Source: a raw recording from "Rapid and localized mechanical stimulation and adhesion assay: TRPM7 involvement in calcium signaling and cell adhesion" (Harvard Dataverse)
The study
The authors vibrate the soft gel beside human umbilical vein endothelial cells (HUVECs) with a glass probe and measure intracellular calcium. One series varies the gel coating; the other compares siRNA against the channel TRPM7 with non-targeting siRNA.

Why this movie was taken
It is one of many single-field recordings collected to compare these conditions; this one is TRPM7 siRNA, given 2 days earlier, on a fibronectin-coated 20 kPa polyacrylamide gel at 37 C. Left: DIC. Right: same field, YPet/ECFP ratio of the Cameleon sensor (higher = more calcium): blue 1.5 or less, cyan 2.0, green 2.7, yellow 3.7, red 5 or more. Brightness follows sensor fluorescence; colour in dim areas is unreliable, and YPet saturates in the brightest pixels, lowering the ratio there. Widefield, 40x; pixel size not recorded. 21 unevenly spaced frames: 1-5 at 0-120 s (every 30 s), 6-19 at 320-448 s (about every 10 s), then 478 and 508 s. The stimulus (about 207 Hz, probe about 6 µm from the cell edge) falls in the unfilmed gap at 120-320 s; its exact time and the probe's position are not recorded. No bleach or drift correction.

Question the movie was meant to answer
Does calcium in a TRPM7 siRNA-treated cell change after local vibration of the gel and, if so, where and for how long?

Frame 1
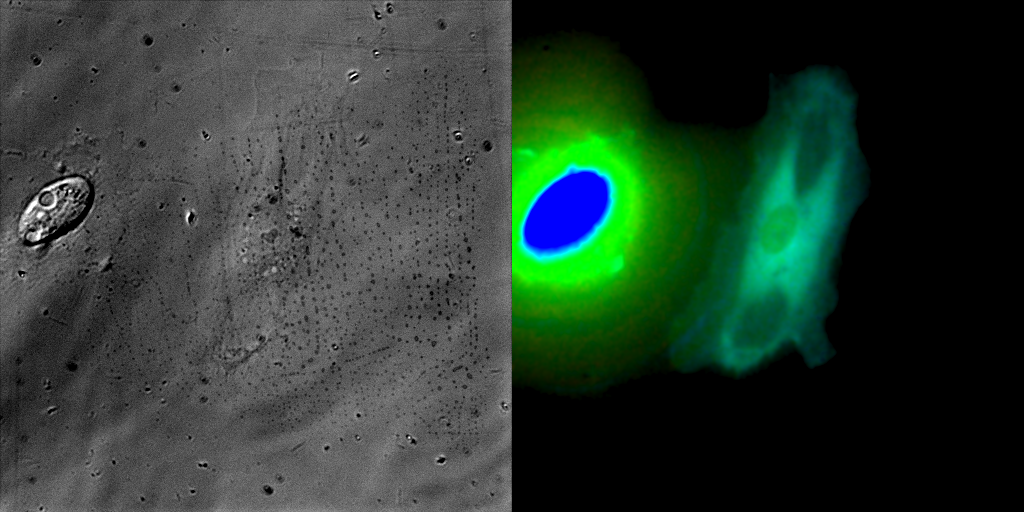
A single spread endothelial cell grips a soft, fibronectin-coated gel, probably through integrin adhesions linked to its actin stress fibres, so that movement of the gel can pull on the cell from below. Endothelial cells normally hold cytosolic calcium near 100 nM by pumping it out of the cell and into the ER. Force can open calcium-permeable channels in the membrane, and in HUVECs on vibrated gels the entering calcium triggers further release from the ER through phospholipase C and IP3 (PMC3203865). TRPM7, a channel fused to a kinase, is a candidate for that entry route. Here siRNA should have lowered it, though how far in this cell is unknown. The vibration will test whether the cell still answers.

Before the stimulus, the cell appears to be at rest: its Cameleon ratio is low, roughly 2 to 2.3, and fairly even from end to end, with no local hotspot. The nucleus reads slightly higher, about 2.4, which may reflect the sensor's surroundings there rather than more calcium. The neighbouring cell has a thick, compact body with only a thin, ragged skirt around it in DIC, so it is poorly spread and may be detaching or unhealthy. Its body's very low ratio cannot be trusted because YPet saturates, and its glare spreads toward the near edge of the spread cell, making that flank less reliable.

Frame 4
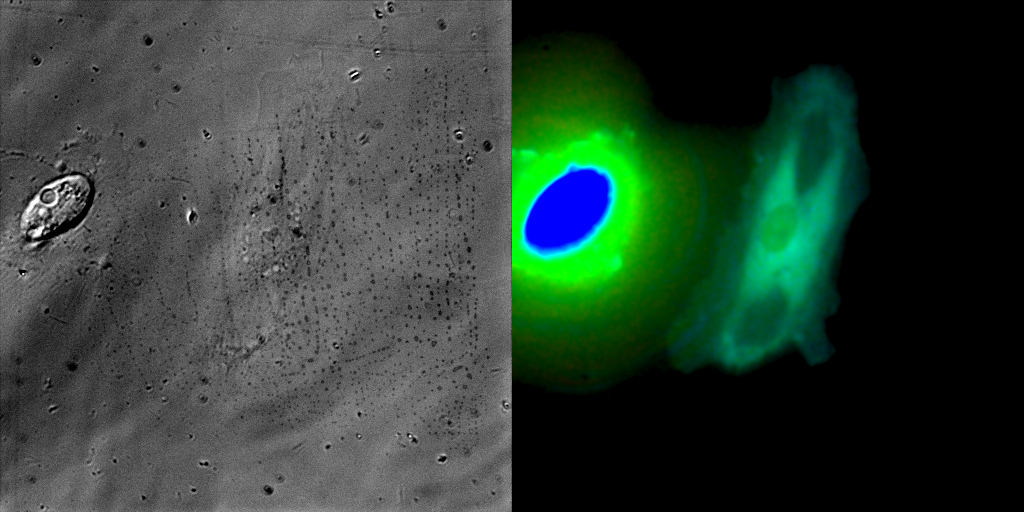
The spread cell is holding its resting calcium steady, with leak into the cytosol apparently matched by pumping out of the cell and back into the ER. Its Cameleon ratio stays near 2 to 2.3 in all four baseline frames, with no hotspot, travelling wave or sustained drift, and its outline barely changes, so its grip on the gel also looks stable.

This matters because endothelial cells can fire spontaneous calcium transients, and a quiet baseline makes any later rise easier to link to the vibration. With about 30 s between frames (which puts this one at roughly 90 s in real time), a brief transient could still have been missed. The nucleus keeps its slightly higher ratio, which fits a fixed difference in sensor surroundings better than a passing calcium signal. Steady resting calcium does not show how much TRPM7 remains, since other leak and pump pathways could maintain it.

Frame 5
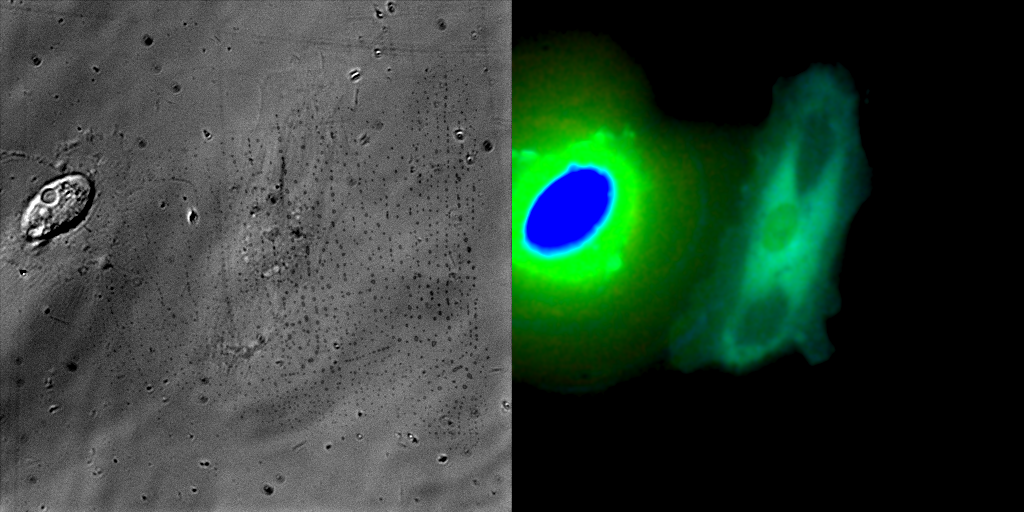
The spread cell stays at rest through this last frame before the stimulus (about 120 s in real time), so calcium leak and pumping still appear nearly balanced after two minutes. Its Cameleon ratio remains near 2.1 to 2.3 along its length. The step from the previous frame is no larger than the earlier flicker, although over the whole baseline the ratio has crept up by about 0.05 across the cell. That may be a slow change in resting calcium or in the sensor, and it sets the smallest later change worth trusting. There is no hotspot or wave, and the nucleus keeps its small offset. Most of the outline holds, but a thin corner of the end farthest from the prong has drawn back slightly, which is ordinary edge remodelling. The neighbour is also unchanged, though its saturated signal still says nothing about its calcium.

This cell therefore serves as its own control. The vibration comes in the unfilmed 200 s that follow, and calcium transients in endothelial cells can rise and decay within tens of seconds to minutes. A raised ratio in the next frame would suggest a response to the vibration, whereas a resting one could not rule out a brief rise already cleared by the pumps.

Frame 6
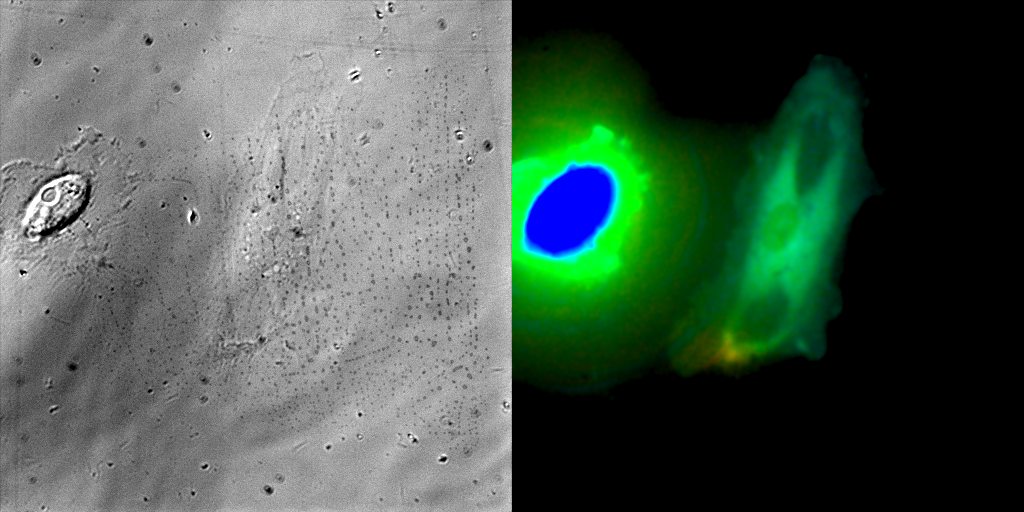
The spread cell now has a local calcium rise at one end, while the rest of its cytosol is still close to rest. In this first frame after the vibration (about 320 s in real time), the Cameleon ratio in the end corner nearest the neighbour has climbed from about 2.2 to about 3.6. The body reads about 2.35 to 2.45 and the nucleus about 2.55, only 0.1 to 0.15 above the last baseline frame. This slight, cell-wide lift could be the first spread of the signal or just the baseline creep continued over 200 s.

Calcium at the corner is probably entering, or being released from the ER, faster than local buffers and pumps can clear it. In earlier work with this method, imaging resumed immediately after vibration, and local calcium rises lay in the part of the HUVEC nearest the probe (PMC3203865), so the corner is probably the mechanically pulled end. Stretch-activated channels, remaining TRPM7 or a small membrane injury could each be the source, and a spontaneous signal is still possible. The corner is dim and lies in the neighbour's glare, but that glare read the same before the stimulus without a hotspot and would dilute the rise rather than create it. The cell's margins have also shifted during the gap, with the far end narrower and its tip extended, suggesting edge remodelling.

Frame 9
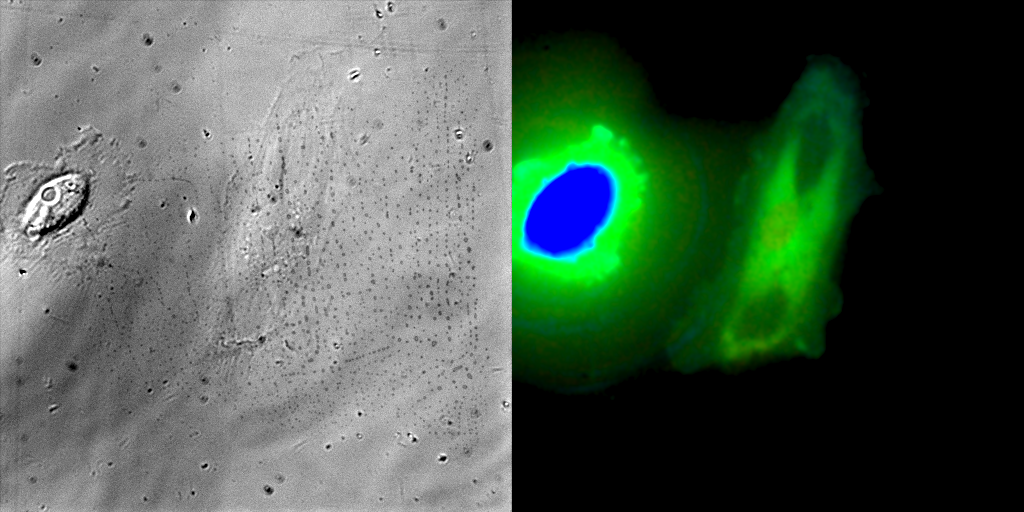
The spread cell turns its local calcium rise into a broad but weakening one, which spreads from the corner through the body while the corner begins to recover. Over about 28 s of real time, the corner first climbs further, to a Cameleon ratio of about 3.8 at 330 s, and the hotspot widens along the end margin. The body rises from about 2.4 to 2.75 to 2.8 and the nucleus from about 2.55 to 3.0. The corner then falls to about 2.9. The peak comes later and is smaller with distance: at about 330 s in the corner, 337 to 348 s in the body, and only about 2.4 at the far end, which rises least.

This order fits a wave or spreading signal that loses strength as it travels, rather than one regenerated at full size along the cell. The far end has nonetheless made most of its small rise by 330 s, sooner than buffered calcium would be expected to diffuse the length of the cell. ER release through IP3 receptors therefore probably helps to carry the signal; in HUVECs given this kind of vibration, blocking phospholipase C or emptying the ER left mainly local responses (PMC3203865). The frames cannot show that mechanism directly. The corner's quick fall argues against a persistent membrane tear and could reflect pumping as well as spread into the body. TRPM7 knockdown has not abolished calcium signalling here.

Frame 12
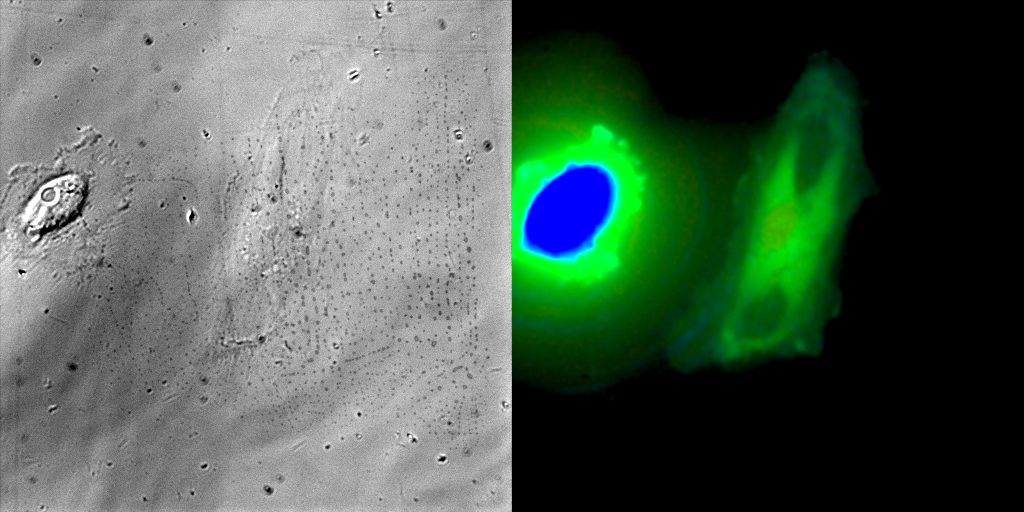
The spread cell clears the calcium excess where it began, while the body and far end hold their rise. Over about 30 s of real time, the Cameleon ratio in the corner falls from about 2.9 to 2.5, most of it in the first 20 s, and the end margin falls from about 3.0 to 2.7. The main body barely moves, at about 2.7 to 2.8, the nucleus stays just below 3.0 with its small offset, and the far end sits at its own peak of about 2.4, against 2.1 to 2.2 before the stimulus. The steep gradient along the cell has largely gone, leaving calcium modestly raised throughout.

At the margin, removal now exceeds supply, through plasma membrane pumps, ER reuptake or spread into the body. The thin margin has more membrane per volume, which may help it recover faster. In the body, removal and supply are close to balance, as expected if calcium is still arriving from the margin or from ER release or entry.

No second hotspot appears and the outline mostly holds, further weakening the case for a lasting membrane tear. This one cell cannot show whether TRPM7 knockdown made the response smaller or shorter.

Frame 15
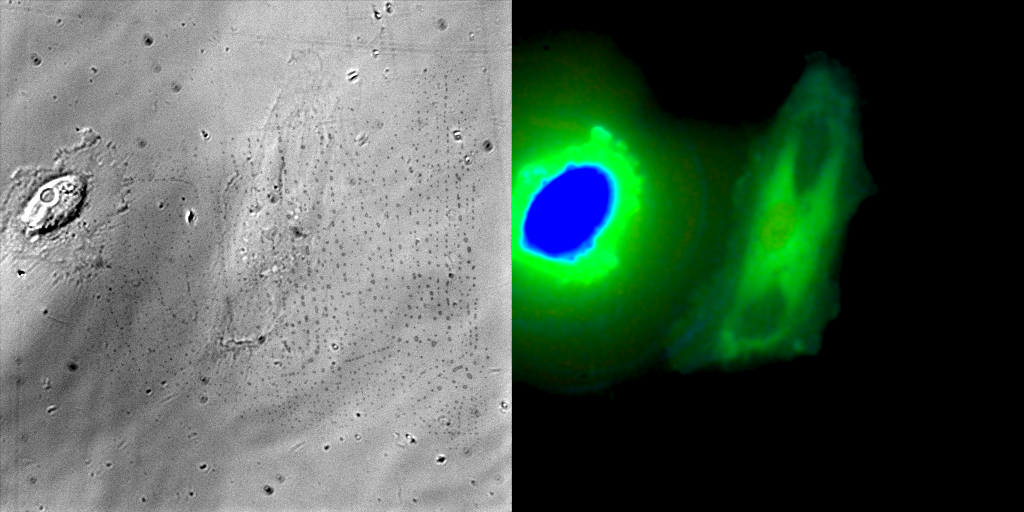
The spread cell begins a slow recovery along most of its length, with removal of calcium now slightly ahead of supply. Over about 30 s of real time (to roughly 410 s), the Cameleon ratio in the body slips from about 2.7 to between 2.65 and 2.7, against 2.2 to 2.3 at rest. The nucleus eases from just below 3.0 to about 2.9, and the far end from about 2.4 to 2.35. The corner stays near 2.5, so its early fast fall has stopped short of its resting 2.2.

A fast fall at the origin followed by a slow tail everywhere is expected once the gradient has evened out and as pumps and ER reuptake slow at lower calcium. Store-operated entry, which refills a depleted ER in other endothelial cells (PMC5316956), could also hold calcium up, as could calcium coming off buffers or the sensor. The ratio alone cannot separate these, and uncorrected bleaching could shift it slightly. No new hotspot or second wave appears and the outline holds, so the cell is not visibly oscillating or losing adhesion.

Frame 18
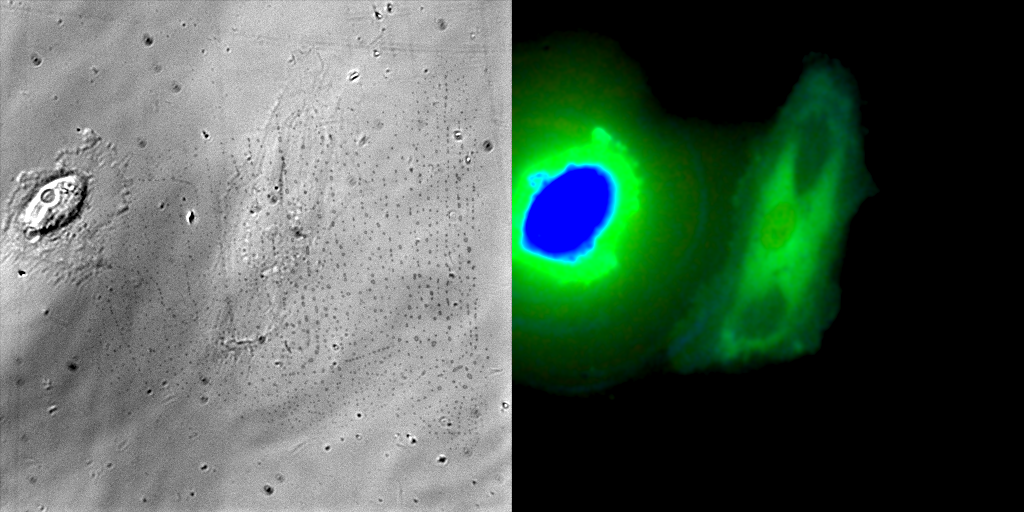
The spread cell continues its slow recovery, with calcium removal still only just ahead of supply. Over about 30 s of real time (to roughly 440 s), the Cameleon ratio in the body drifts from just under 2.7 to about 2.6, a step only about twice the frame-to-frame flicker, and the nucleus from about 2.9 to 2.8, keeping its offset. The ends remain modestly raised, at about 2.3 at the far end and 2.4 to 2.5 at the initiating corner, against 2.15 and 2.2 at rest. No new hotspot forms at that corner, so whatever started the wave is no longer producing a visible signal there.

Calcium therefore remains above rest throughout the cell about two minutes after the first visible rise, and the body still holds roughly two thirds of its peak increase. Slow ER refilling with some store-operated entry would fit this, and bleaching could contribute a little to the drift.

In the neighbour, a small patch beside the cell body shows a gradually lower ratio. Because YPet saturates there, this probably reflects cytoplasm thickening or gathering locally, perhaps in a bleb or ruffle, rather than falling calcium.

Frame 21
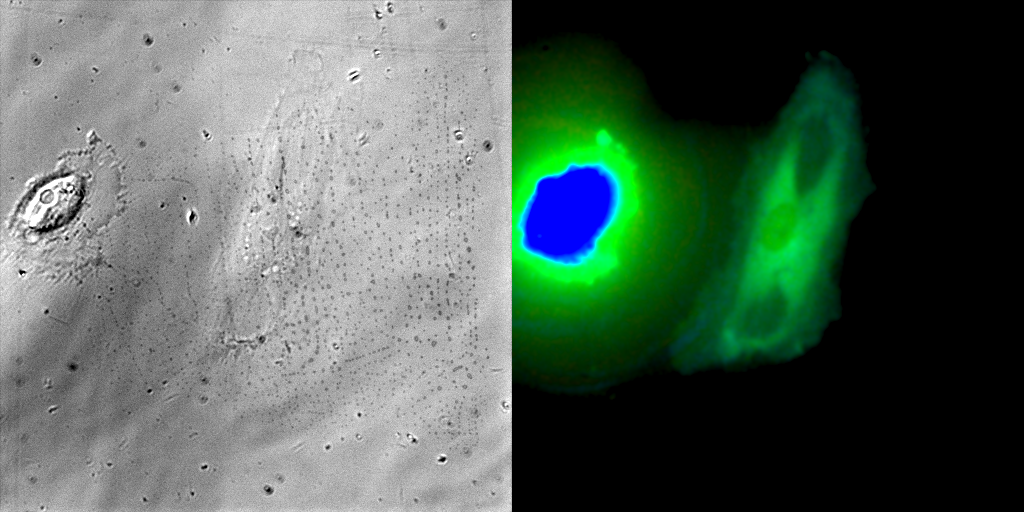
The spread cell is still only part of the way back to rest, with calcium removal slightly ahead of supply. Over about 70 s of real time (to 508 s), the Cameleon ratio in the body eases from about 2.6 to 2.5 and the nucleus from about 2.8 to 2.7, keeping its small offset. Both still hold about half of their peak increase. The far end is near 2.3 and the initiating corner near 2.35 to 2.4, each slightly above rest. The steady decline argues against a fixed entry plateau, though a slowly falling supply or bleaching could contribute. The far tip reshapes into rounded, ruffle-like projections without a local calcium rise, so its margin is still remodelling.

After vibration, then, this TRPM7 siRNA-treated cell showed a rise that began at one corner and spread through the body with falling strength. The corner's large peak collapsed within about 30 s, whereas the smaller rise in the body had only half cleared three minutes after it was first seen. Knockdown did not prevent signalling, but the residual TRPM7 remains unknown.

In the neighbour, the low-ratio patch merges with the saturated cell body, supporting local cytoplasmic thickening, perhaps as a bleb or contraction, rather than a calcium fall.

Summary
An endothelial cell keeps cytosolic calcium low by pumping it out and into the ER. Force on its adhesions can open entry channels, and release through IP3 receptors can carry the signal further. Here the spread cell rested at a Cameleon ratio of about 2 to 2.3 from 0 to 120 s, with only a slight upward creep. At 320 s, the first frame after the unfilmed vibration, the corner nearest its neighbour read about 3.6 while the body was only 0.1 to 0.15 above its last baseline. The corner peaked at about 3.8 at 330 s. The signal spread along that end margin and, by about 350 s, the body had reached 2.75 to 2.8 and the nucleus 3.0; the far end rose least, to 2.4. This order fits a wave that weakens with distance, probably helped by ER release. The corner fell to about 2.5 by 370 s, whereas the body and far end stayed near their peaks until about 380 s and then declined slowly. At 508 s the body was still about 2.5, with roughly half of its rise remaining. The cell stayed attached, and no second wave appeared in the frames.

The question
Largely answered for this cell. Calcium changed after the stimulus: it was nearly steady in frames 1-5, raised at one corner in frame 6 (320 s), highest there in frame 7 (330 s), spread through the body by frame 9 (about 350 s), and slowly falling in the body from about frame 12. The corner had lost more than half of its rise by 348 s; the body stayed above rest to the end of the film, at least 150 s. The third of the cell farthest from that corner rose 0.44 times as much as the nearest third, just under the one half used in earlier work to call a response global (PMC3203865).

Vibration is the likely cause. Imaging resumes directly after it, and the five other recordings examined also show a rise in the first frame after the stimulus and none before, though one of them is too noisy to weigh heavily. The exact stimulus time and probe position are still unrecorded, so a spontaneous signal is not excluded. In two non-targeting recordings the rise was larger and filled the whole cell, while two other TRPM7 siRNA recordings ranged from mostly local to barely global. That is suggestive only: the cells are few and the residual TRPM7 is unknown.

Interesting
The rise began at one end of the cell. In the earlier work the probe sat on one side of the cell and local responses lay nearest to it (PMC3203865), so the probe most likely pulled at this end; my confidence is moderate. ATP leaking from the poorly spread neighbour could instead have triggered IP3 signalling there, with low confidence. A recorded probe position, apyrase and P2Y blockers would separate them.

The signal lost strength along the cell. Reduced entry through TRPM7 might leave too little calcium or IP3 to drive full ER release: in human mesenchymal stem cells pulled by laser tweezers, TRPM7 siRNA cut the share of cells with calcium oscillations from 45% to about 5% (PMC4337650). However, 20% of untreated HUVECs also gave local responses to vibration (PMC3203865), so confidence is low. Matched cells with measured TRPM7 would test it.

The body and nucleus cleared much more slowly than the initiating corner. I am confident of the order, but not of its cause: spread of calcium out of the corner, greater pump membrane per volume at the thin edge, or store-operated entry. Removing external calcium, inhibiting SERCA or Orai, and bleach controls would test this. The film ends before recovery is complete.

The spread cell's edges changed across the stimulus gap: the far end narrowed and its tip extended, the prong at the other end became less distinct, and a DIC ridge near the initiating margin became clearer. Calcium or force may have driven remodelling, but 200 s of ordinary motility or a focus change could look similar. My confidence is moderate for the outline and low for the link; actin imaging through the gap, with BAPTA-loaded and unstimulated controls, would test it.

